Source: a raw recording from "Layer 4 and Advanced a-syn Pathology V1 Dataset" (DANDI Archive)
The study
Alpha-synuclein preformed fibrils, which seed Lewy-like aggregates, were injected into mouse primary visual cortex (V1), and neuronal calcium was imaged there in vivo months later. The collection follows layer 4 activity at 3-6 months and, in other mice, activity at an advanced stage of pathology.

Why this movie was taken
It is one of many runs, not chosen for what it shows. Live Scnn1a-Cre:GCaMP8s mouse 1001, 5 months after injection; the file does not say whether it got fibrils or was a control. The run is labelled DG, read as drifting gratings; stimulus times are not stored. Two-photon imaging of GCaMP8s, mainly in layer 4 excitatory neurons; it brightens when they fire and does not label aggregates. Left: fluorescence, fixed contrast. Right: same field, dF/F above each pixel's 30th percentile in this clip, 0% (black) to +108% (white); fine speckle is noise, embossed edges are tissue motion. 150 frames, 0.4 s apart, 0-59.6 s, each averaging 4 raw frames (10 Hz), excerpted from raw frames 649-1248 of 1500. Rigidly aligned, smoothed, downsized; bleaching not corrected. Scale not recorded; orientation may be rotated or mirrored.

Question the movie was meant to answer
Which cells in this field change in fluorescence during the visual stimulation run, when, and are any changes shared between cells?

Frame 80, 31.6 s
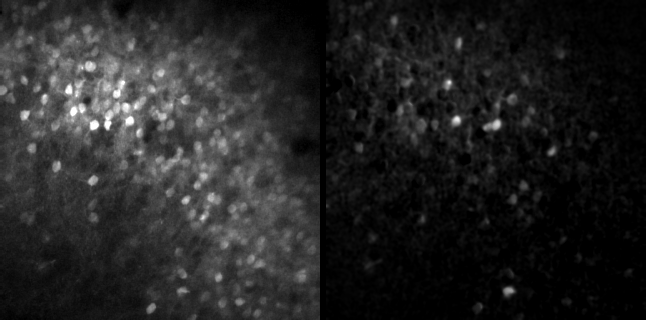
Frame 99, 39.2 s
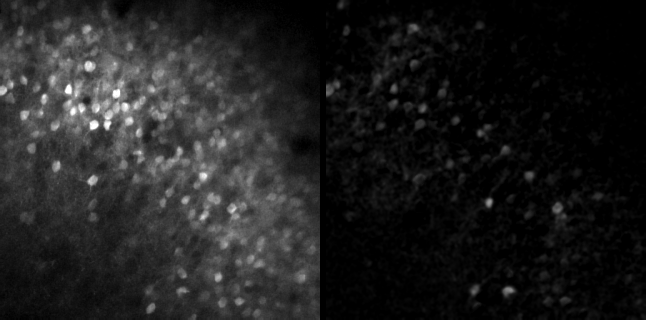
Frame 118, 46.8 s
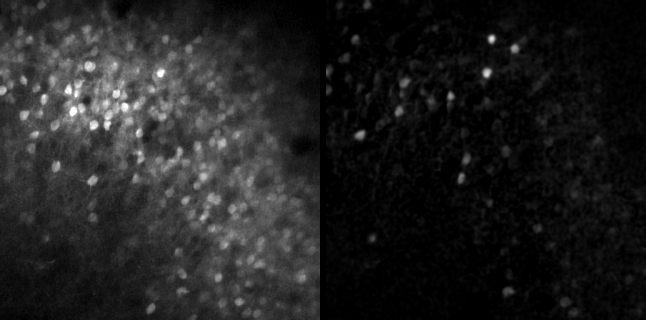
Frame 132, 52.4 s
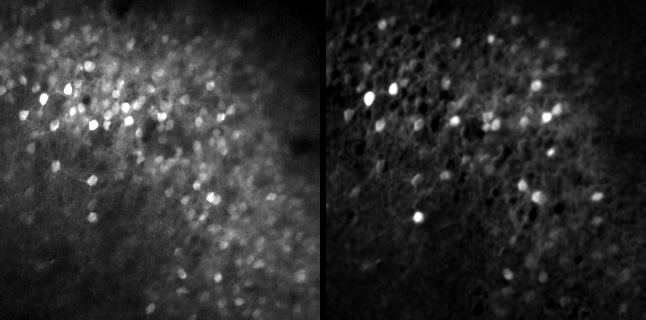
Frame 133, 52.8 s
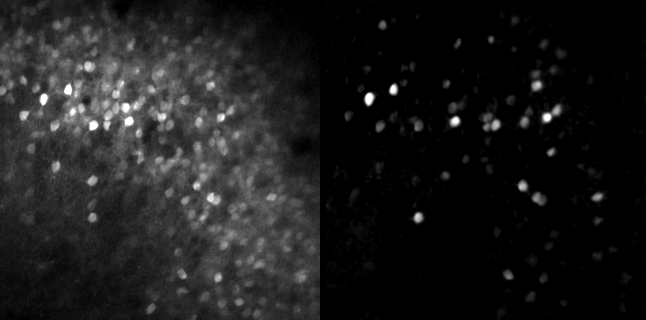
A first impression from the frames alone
The ensemble that returns does so in a different order. Seen: in the first episode the mid-band soma and the touching pair are already strong at 31.6 s, while the upper-band soma is only moderate at 34.0 s and intense at 35.6 s. In the second episode the upper-band soma is already moderate at 49.2 s and intense at 50.8 s, when the pair and mid-band soma are still weaker; the mid-band soma is strongest around 52.4-54.8 s. Established: fixed tuning to one repeated stimulus would predict similar latencies. Inference: the same cells may be reached by a different stimulus sequence, by input travelling across the map in the other direction, or by internally generated activity with flexible order.

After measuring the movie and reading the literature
Same cells return in a different order
In one minute from one mouse's visual cortex, 27 cells active in two separate bursts did not keep their order of joining, perhaps because the animal was shown a changing series of gratings, but the stimulus times were not saved and this cause is untested.

What cannot be tested comes first. Stimulus times, behaviour and injection status are not stored, so cause is open; and the one available proxy, stimulus-like timing within the first episode, was negative.

What is seen is a change of order. In mouse visual cortex layer 4, one burst runs from about 30 to 38 s and another from about 48 to 57 s. Of 148 measured cells, 34 join the first, 52 the second and 27 both, more than the 12 expected by chance. In the dF/F panel the upper-band soma reaches half-scale after all three named comparison cells in the first burst and before all three in the second, by 1-3 s, at three thresholds. In neuropil-corrected traces, whose source panel saturates, the swap with the mid-band soma shrinks to under a second each way and that with the left cell of the pair disappears.

Across the shared group the order is lost and not reversed. Of 196 well-separated pairs among 27 cells, 102 swapped; other settings gave 55-65%. Rank correlations lie between -0.27 and -0.01, none significant. A planted repeat of the same order was recovered at 0.76-0.95. Averaging to 0.4 s and residual motion under half a pixel cannot readily explain shifts of seconds.

A changing series of gratings is the leading guess, at about even odds. Layer 4 cells respond widely and rather broadly to gratings, so successive stimuli would recruit overlapping groups. Rises cluster in steps. Two other grating mice show a 4.0 s clock and the spontaneous run does not; in mouse 1844, 40 of 190 cells keep their phase across cycles. But this movie lacks that 4.0 s clock and has only a weak 2.0 s rhythm, and two other grating runs, one of them from this mouse, show neither. Ongoing or arousal-linked activity is therefore a close rival: the same mouse's spontaneous run has equally abrupt state changes. Travelling input finds no consistent gradient.

Recurrence elsewhere could be tested in only one of five movies, where 11 cells also showed no preserved order.

The nearest paper opened reports recurring layer 2/3 ensembles with changing membership and persistent short sequences. What remains new is descriptive: two partly shared layer 4 bursts in one clip without a common seconds-scale order. Nothing is shown about alpha-synuclein.

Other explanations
(1) Ongoing, arousal- or movement-related activity with flexible membership (about 38%). For: the same mouse's spontaneous run has abrupt population state changes at least as strong (edge 0.88 vs 0.79 here); no clock inside episode 1. Against: 2.0 s structure over the whole run; stepped rises. Untested: no behaviour stored.
(2) Same stimulus repeated and order variable through internal dynamics, including pathology (about 5%). Not excluded; stimulus, injection and control are unknown. 
(3) Input crossing the map in opposite directions (about 3%). Against: no consistent onset gradient; best is x in episode 2, rho 0.32 (p=0.04) to 0.43 (p=0.02) in neuropil-corrected traces, but 0.09-0.30, not significant, in the dF/F panel, and near zero in episode 1.
(4) Motion, neuropil or display artefact (about 4% for loss of order). Against: residual shift at most 0.5 px, uncorrelated with the cells; planted order recovered; both traces agree over the group. For: saturation alters one named comparison.

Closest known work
Nearest: PMC8376248 (passages opened). Mouse V1 layer 2/3 two-photon ensembles recur and change membership over weeks; seqNMF sequences of about 1 s persist in spontaneous and evoked activity. Same: recurring, partly shared ensembles. Differs: layer 2/3, known stimulus, preserved short sequences; here layer 4, two bursts, order over seconds not kept.
PMC10212951 (passages opened): monkey V1/V4 sequences with stimulus-specific rank order. Differs: electrodes, early transient, known stimuli.
PMC9981605 (passages opened): mouse V1 layer 2/3 under random or rotating gratings, 4 Hz; tuned cells follow orientation. Differs: stimulus known.
PMC7092962 (passages opened): about 90% of mouse layer 4 neurons respond to gratings, with broader tuning; gives the ingredient for overlapping groups. No order analysis.
PMC8643497 (passages opened): fibril-seeded mice, more activity and whisking-related correlation in somatosensory layer 2/3. No order analysis.
Left as new: only the descriptive case, loss of seconds-scale order between two partly shared layer 4 bursts in one clip; no new mechanism.

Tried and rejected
Whole-ensemble reversal: early/late table 8/16 and 15/9, Fisher p=0.08; 52-65% of pairs swapped where 50% means no relation and 100% reversal. Late-minus-early patterns anticorrelated: eight variants from +0.08 to -0.39, one with p<0.05. Swapped A-B then B-A blocks: not supported, late-with-late similarity is largest in undeconvolved traces (0.47-0.57). Travelling input: no consistent gradient. An 8.8 s stimulus cycle: p=0.03 here, but the spontaneous run shows about 8.4-8.7 s too (onsets at 8.8 s p=0.02), so not used as evidence.

